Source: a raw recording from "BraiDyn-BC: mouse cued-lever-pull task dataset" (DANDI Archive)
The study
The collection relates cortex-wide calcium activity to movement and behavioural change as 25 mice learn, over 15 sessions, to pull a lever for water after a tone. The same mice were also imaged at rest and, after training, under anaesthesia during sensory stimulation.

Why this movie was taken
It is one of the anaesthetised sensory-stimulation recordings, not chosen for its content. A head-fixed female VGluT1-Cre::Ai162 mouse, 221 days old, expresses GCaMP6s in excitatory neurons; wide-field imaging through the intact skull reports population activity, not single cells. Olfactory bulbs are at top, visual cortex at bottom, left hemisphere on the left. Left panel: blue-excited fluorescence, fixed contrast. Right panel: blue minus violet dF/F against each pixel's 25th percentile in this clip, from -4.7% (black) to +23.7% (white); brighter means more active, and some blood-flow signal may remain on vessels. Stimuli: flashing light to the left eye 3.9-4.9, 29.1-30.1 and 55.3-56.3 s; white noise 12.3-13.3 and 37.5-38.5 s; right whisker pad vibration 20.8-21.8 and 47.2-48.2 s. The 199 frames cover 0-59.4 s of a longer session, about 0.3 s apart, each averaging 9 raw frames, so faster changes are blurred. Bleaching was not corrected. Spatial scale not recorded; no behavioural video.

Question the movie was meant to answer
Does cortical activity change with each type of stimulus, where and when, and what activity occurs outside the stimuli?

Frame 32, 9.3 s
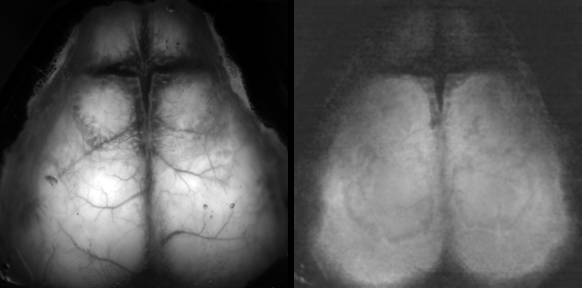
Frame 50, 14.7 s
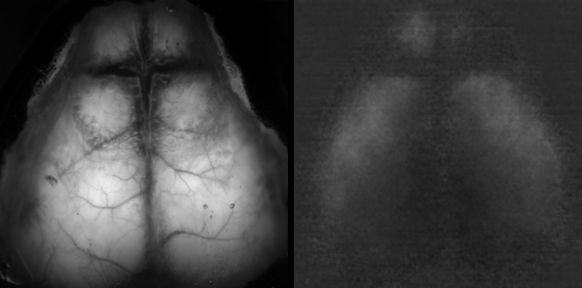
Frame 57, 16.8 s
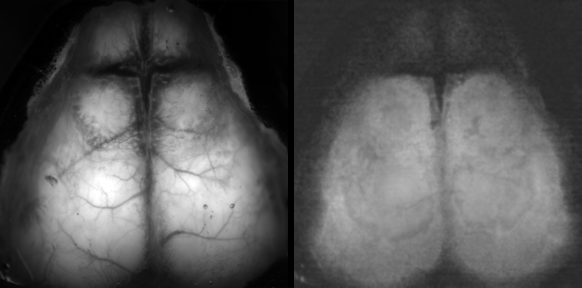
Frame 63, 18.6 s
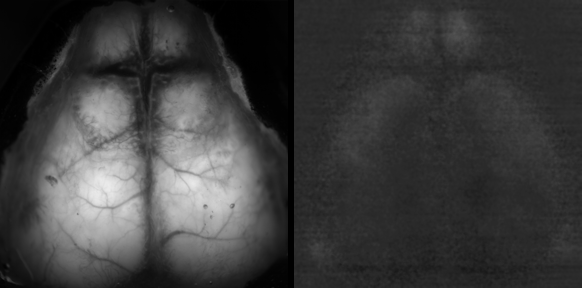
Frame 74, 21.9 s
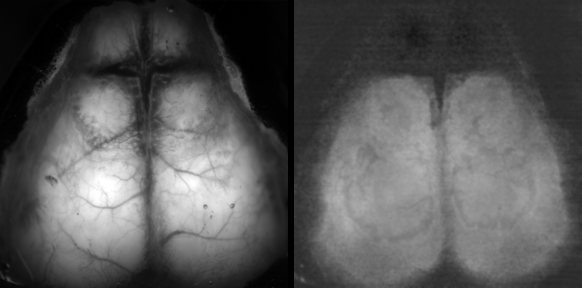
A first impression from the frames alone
The parietal sites that outlast waves lie at or near the deepest-silenced spots, with opposite left and right biases. Seen: compact parietal foci stay bright as waves end (left at 27.0 and 39.0 s, right at 33.3-33.9 s, both at 59.4 s) and lead one ignition (40.8 s). At nearly the same positions, compact dark spots mark some silences: paired at 8.4 s, mainly right at 28.8, 47.4 and 53.7 s. The left site usually persists longer, while the right more often forms the dark spot. The notes treat the foci only as recurrent hubs. Inference: these may be sites of unusually strong bistability, with stronger recurrence and also stronger adaptation or inhibition, and with a hemispheric imbalance. A simpler alternative is higher optical or indicator gain, which would enlarge both bright and dark extremes. Gain alone does not easily explain why the favoured side changes between waves or why the foci lead only some waves.

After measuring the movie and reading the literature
Parietal twin spots: real, but not specially silenced
In one anaesthetised mouse, mirror-paired small parietal patches outlast some brain-wide waves and started one of nine, but the claims that they are the most deeply silenced places and that left and right are biased in opposite ways did not survive testing.

The central claim, that sites outlasting waves are also the deepest-silenced ones with opposite hemispheric biases, did not hold up. The deciding tests by spikes, raw violet frames, atlas and full session could not be run.

What is seen: under anaesthesia cortical activity alternates between broad waves and silences, and mirrored parietal patches stand out. At wave ends the left was at or above the 99th percentile of local contrast in 4 of 9 waves and the right in 3 of 9, by 1-3% dF/F against noise of about 0.2%. They led 1 of 9 waves, at 40.8 s, about 0.4-0.5 s before visual points and 12-14 px behind the offset foci. Dark spots lie within about 1-13 px of the bright ones and are present in blue fluorescence.

What the darkness means is mixed. At 8.4 s and as the waves after 29.1 and 55.2 s begin, neighbours are rising and the patches are not, or only later. In the silences proper the right patch is at or below the 10th percentile of local contrast in 6 of 9, the left in 3 of 9. The whole-clip minimum falls on the right patch, but brighter places generally go darker (rho -0.74). The first half supports special depth; the second half does not, nor does the clip without display-clipped frames or after normalising variability. Left exceeded right at offset in 7 of 9 waves (p=0.18) and was less dark in 6 of 9 (p=0.51). Rebound after strong activity is not seen, but nine waves are few.

I also tested my own alternative, a site of unusually variable recruitment order. Contrast variability was at the 97-98th percentile, but without the single leading wave fell to 90 and 77; latency variability was ordinary; two other mice gave 63-87. I keep only an ordinary reading: a bilateral parietal module, also visible awake in this mouse, with a larger swing and small wave-to-wave timing differences. Cause and area are untested. Similar foci were seen by eye in two other mice, one only unilaterally.

Processing could contribute: 9-frame averaging and slow GCaMP6s blur timing; the 25th-percentile zero and black clipping exaggerate depth; one minute of a longer session gives nine waves. Averaging alone would not create mirrored compact foci in unmixed blue light (inference).

The nearest opened paper, PMC7096182, reports strong activation and deactivation of a medial retrosplenial-parietal network around ripples. Kuroki et al. 2018, by title on slow-wave hubs in association cortex, was not opened and probably precedes the hub idea. Little is left as new.

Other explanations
1. Strong bistability with stronger adaptation or inhibition (reader's idea; about 8%). For: both polarities at one place; right silence depth in the first half. Against: silence and preceding-offset contrast correlate positively, L rho 0.55 p=0.12, R 0.63 p=0.07, n=9 (not significant; slow calcium decay also pushes positive); depth lost in the second half and after normalisation. Membrane or spike test not possible.
2. Optical or indicator gain alone (about 15%). For: rho -0.74 p5-p95, slopes of 1.12-1.13, depth lost after SD normalisation, brightest image area. Against: residual contrast SD 0.9-1.0% against 0.2% noise, changing sign, one leading wave.
3. Baseline reference (25th percentile) plus display clipping: contributes to apparent depth (static right contrast -0.22%; minimum moves without clipped frames). Cannot make contrast vary between silences. As main cause about 7%.
4. Blood-flow residue (about 2%): blue-only foci match; violet mostly small, with the exceptions listed.
5. Fixed hemispheric imbalance (about 3%): 7 of 9 and 6 of 9, not significant, one minute of one mouse, one-sided stimuli.

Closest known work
Nearest opened: PMC7096182 (passages), voltage/glutamate imaging around hippocampal ripples in mice: a medial retrosplenial-parietal subnetwork has among the strongest activation and the strongest preceding deactivation. Same: large excursions both ways in a network including parietal cortex. Differs: ripple-locked regional averages in one hemisphere, retrosplenial strongest, no compact paired spots. What is left as new is only the description of compact mirrored parietal foci at wave ends in these mice.
PMC5401891 (passages): slow-wave motifs with different origins under pentobarbital; no parietal foci or silence spots.
PMC11116703 (passages): ICA under isoflurane with two posterior parietal components, retrosplenial dominant; no wave ends.
PMC10011502 (passages): per-pixel adaptation inferred from wide-field slow waves; no paired parietal site in passages read.
PMC5174115 (passages): review, slow waves can be local and follow functional networks.
PMC6048140 (passages): model of persistent UP states.
PMC5582872 (abstract only): bistable UP-DOWN network.
Not opened: Kuroki et al. 2018, Cell Reports, 'Excitatory neuronal hubs configure multisensory integration of slow waves in association cortex' (ref. 32 of the source). Not found by search; by title probably the closest.

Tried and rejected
Deepest-silence coincidence: held on whole clip and first half, failed without clipped frames, in second half and after normalisation. Rebound: opposite sign, not significant. Pure gain: does not explain sign changes, though it explains much of the depth. Blood flow: unlikely. Left-right opposition: not significant. 'Swing node': my own earlier reading, weakened by leave-one-wave-out, latency and two other mice. Whole-clip left blue/corrected correlation is only 0.14, and blue-only p95 at the left site is low (percentile 24), probably because the left panel is near saturation there (level 244), so left blue-only statistics are weak. A check was a syntax error.

